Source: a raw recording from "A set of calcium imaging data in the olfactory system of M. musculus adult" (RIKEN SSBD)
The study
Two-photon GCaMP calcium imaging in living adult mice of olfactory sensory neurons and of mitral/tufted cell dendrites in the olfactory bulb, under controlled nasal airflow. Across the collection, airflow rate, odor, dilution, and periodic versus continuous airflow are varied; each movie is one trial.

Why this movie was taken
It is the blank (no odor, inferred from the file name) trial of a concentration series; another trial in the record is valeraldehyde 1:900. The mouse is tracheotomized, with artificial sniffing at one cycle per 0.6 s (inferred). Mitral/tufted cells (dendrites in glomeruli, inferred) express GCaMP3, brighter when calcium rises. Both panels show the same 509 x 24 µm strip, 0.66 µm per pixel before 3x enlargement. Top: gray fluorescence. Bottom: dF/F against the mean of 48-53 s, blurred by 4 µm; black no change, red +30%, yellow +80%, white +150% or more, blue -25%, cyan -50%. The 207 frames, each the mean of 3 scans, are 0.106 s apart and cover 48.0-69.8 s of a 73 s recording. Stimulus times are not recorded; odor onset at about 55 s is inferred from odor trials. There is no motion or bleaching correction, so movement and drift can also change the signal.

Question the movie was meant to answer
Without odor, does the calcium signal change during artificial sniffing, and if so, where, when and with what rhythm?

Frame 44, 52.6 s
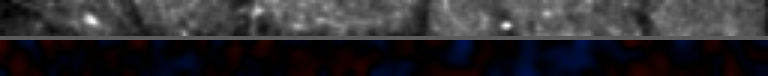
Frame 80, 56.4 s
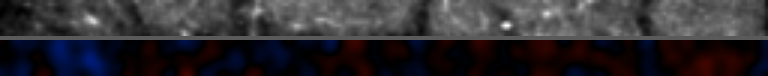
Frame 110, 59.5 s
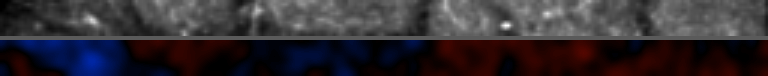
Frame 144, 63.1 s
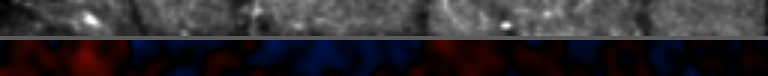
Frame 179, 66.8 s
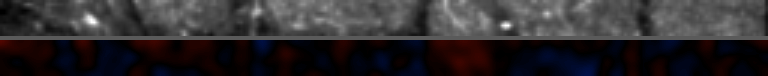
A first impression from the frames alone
Without odor, one glomerulus gives a brief pulse, pauses about one sniff, then enters a low state that deepens slowly and ends within a second. Frames: the jump of about 15% (up to 30% locally) at 55.2-55.4 s returns to near baseline. The low state starts only near 56.3 s, looks deepest in the kymograph around 59-61 s, and is gone by 61.8 s. The notes describe the pulse and low state, but not this shape. Established knowledge: synaptic inhibition after a burst would usually be strongest early and then decay. Inference: slow deepening with a quick end suggests something maintained for the whole stimulus window. Candidates are a flow or pressure change that withdraws airflow-driven sensory input, sustained inhibition from unseen glomeruli, or a local pressure-driven tissue shift. The odor trial reportedly shows a reduction at the same structure and time, which favours a stimulus-line effect over chance.

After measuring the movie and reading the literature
One glomerulus dims six seconds without odor
In one trial labelled as having no odor, one of six visible areas of a mouse's smell centre flashed once and then dimmed by about a fifth for roughly six seconds before recovering; the cause is untested, and the reported pause and slow deepening are not reliably there.

The tests that would settle the cause, namely repeat blanks, valve and pressure logs, sensory-axon imaging and a second color, are not available. What follows is one event in one territory of six, in one blank trial.

All visible territories carry some sniff rhythm near 1.67 Hz; the left territory carries the largest, about 11% in amplitude. At 55.3 s it shows one sniff peak of +35%, against 9.7 +/- 3.9% for its 23 other positive peaks. It then falls to an average of -18% from 56.2 to 61.4 s and recovers by about 62 s. No other territory does this, and no other 5.2-s period in the excerpt resembles it. The affected area has, by eye, the same borders that separate it from odor-excited neighbours in the valeraldehyde trial. Lateral movement is at most 0.1 um during the low state. The event is real and confined to this territory, but spot and local contrast also drop, so a local focus change cannot be excluded.

The first reader's particular claim was about shape, and this largely fails. The one-cycle average falls without a break from 55.4 to 57.1 s; the apparent pause is the next regular sniff peak riding on that fall. Models with a pause are not clearly better; the best, pause plus ramp, gains 6 BIC units on correlated residuals. After about 57.5 s any further deepening is within background drift. The quick end is genuine. The argument that slow deepening speaks against synaptic inhibition has no footing.

What remains is informative. The sniff rhythm shrinks to 6.2, below all 17 comparison windows (10.4-11.5), while none of the five other territories is reduced. Sniffing continued, and this glomerulus responded less to it. The odor trial shows a low state at the same place, ending at 61.1-61.5 s, without the pulse and deepest early. These coincidences point to the delivery line. I favour, without proof, a change in air flow, or in trace chemicals carried by the air, that withdraws sensory drive (about 0.5). Lateral inhibition from unseen glomeruli is the main rival (0.25), since the odor trial's low state may be ordinary odor suppression.

The source paper could not be read. The nearest paper opened, PMC6597857, reports brief suppression by clean-air inhalation and proposes removal of background odor. Suppressed mitral/tufted signals usually follow reduced glutamate input (PMC8059884), and airflow-driven activity differs among glomeruli (PMC13116878). The remaining novelty is the six-second plateau across many sniffs.

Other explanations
1. Sustained lateral or feedforward inhibition from unseen glomeruli, or from traces of odor in the blank line (about 0.25). For: in the odor trial the same territory falls by up to 21% when neighbours rise several-fold. Against: no visible neighbour is activated in the blank. Source glomeruli could lie outside the 24 um strip.
2. Intrinsic after-burst inhibition or a spontaneous state change coinciding with the window (about 0.1). For: the pulse precedes the low state. Against: in the odor trial the low state occurs without a pulse; no comparable 5.2-s excursion elsewhere in the blank.
3. Local axial movement or blood-volume change (about 0.15). For: loss scales with brightness; spot and local contrast drop; no calcium-independent channel. Against: in-plane shift at most 0.1 um, the bright spot at x=505 unchanged, borders match the territory, sniff amplitude drops more than the mean.
4. Bleaching, laser drift or display scaling (under 0.01): other territories are flat and the signal recovers.
5. The reported shape as a separate circuit process: not needed. A pulse decaying into a step with first-order decay gives much of the apparent pause; the drift is within background.

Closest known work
Nearest: PMC6597857 (opened, passages read): artificial inhalation with two-photon imaging. Same: clean air alone can suppress mitral, tufted and even some sensory inputs, explained there as removal of background odor. Differs: phasic suppression per 0.25 Hz inhalation. Left as new: a 6-s plateau over many sniffs, with smaller sniff modulation, in one glomerulus in a blank.
PMC8059884 (opened, passages read): same: suppressive mitral/tufted calcium signals usually go with a fall in glutamate input. Differs: odor trials.
PMC13116878 (opened, passages read): same: glomerulus-specific airflow-driven basal activity; some glomeruli shift slightly up or down when air or odor is changed. Differs: awake mice, slow ratiometric maps, no pulse-then-plateau.
PMC3578271 (opened, passages read): same: inhibited glomeruli (11% of responding glomerular regions) and respiration-modulated background. Differs: odor-evoked.
PMC3027679 (not opened, abstract opening only): nasal flow rate reshapes bulb odor responses in rat. Differs: odor responses, electrophysiology.
PMC8691435 (not opened, abstract only): clean air pulses activate bee glomeruli; different animal.

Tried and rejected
The reported pause: the simple model fits about as well; pause plus ramp is only modestly better with correlated residuals. Slow deepening: slope and half-to-half tests fall within background. In the odor trial, late minus early is -5.3 points (null SD 3.1), which leans towards deepening, but its deepest point is early (about -21% near 56.6 s), with a partial recovery at 58 s. Lateral motion, saturation and duplicated frames rejected. Processing: the display is an average of 3 scans, smoothed, enlarged, and normalised to 48-53 s. I used the gray panel, so the blurred dF/F colors are not involved; fixed averaging and smoothing cannot make a change confined to one territory and one time, though they blur single-sniff timing. The baseline choice does not make it, since activity before and after is near zero. The detector offset is not subtracted, so true percentages are probably larger. Kept excerpt 48.0-69.8 s of 73 s: earlier spontaneous dips could not be seen, so the background test rests on about 15 s. Whole-territory averages in the odor trial are contaminated by neighbours; inner ROIs were used. A first registration script failed and was replaced in a check. A last literature search was refused because none remained.

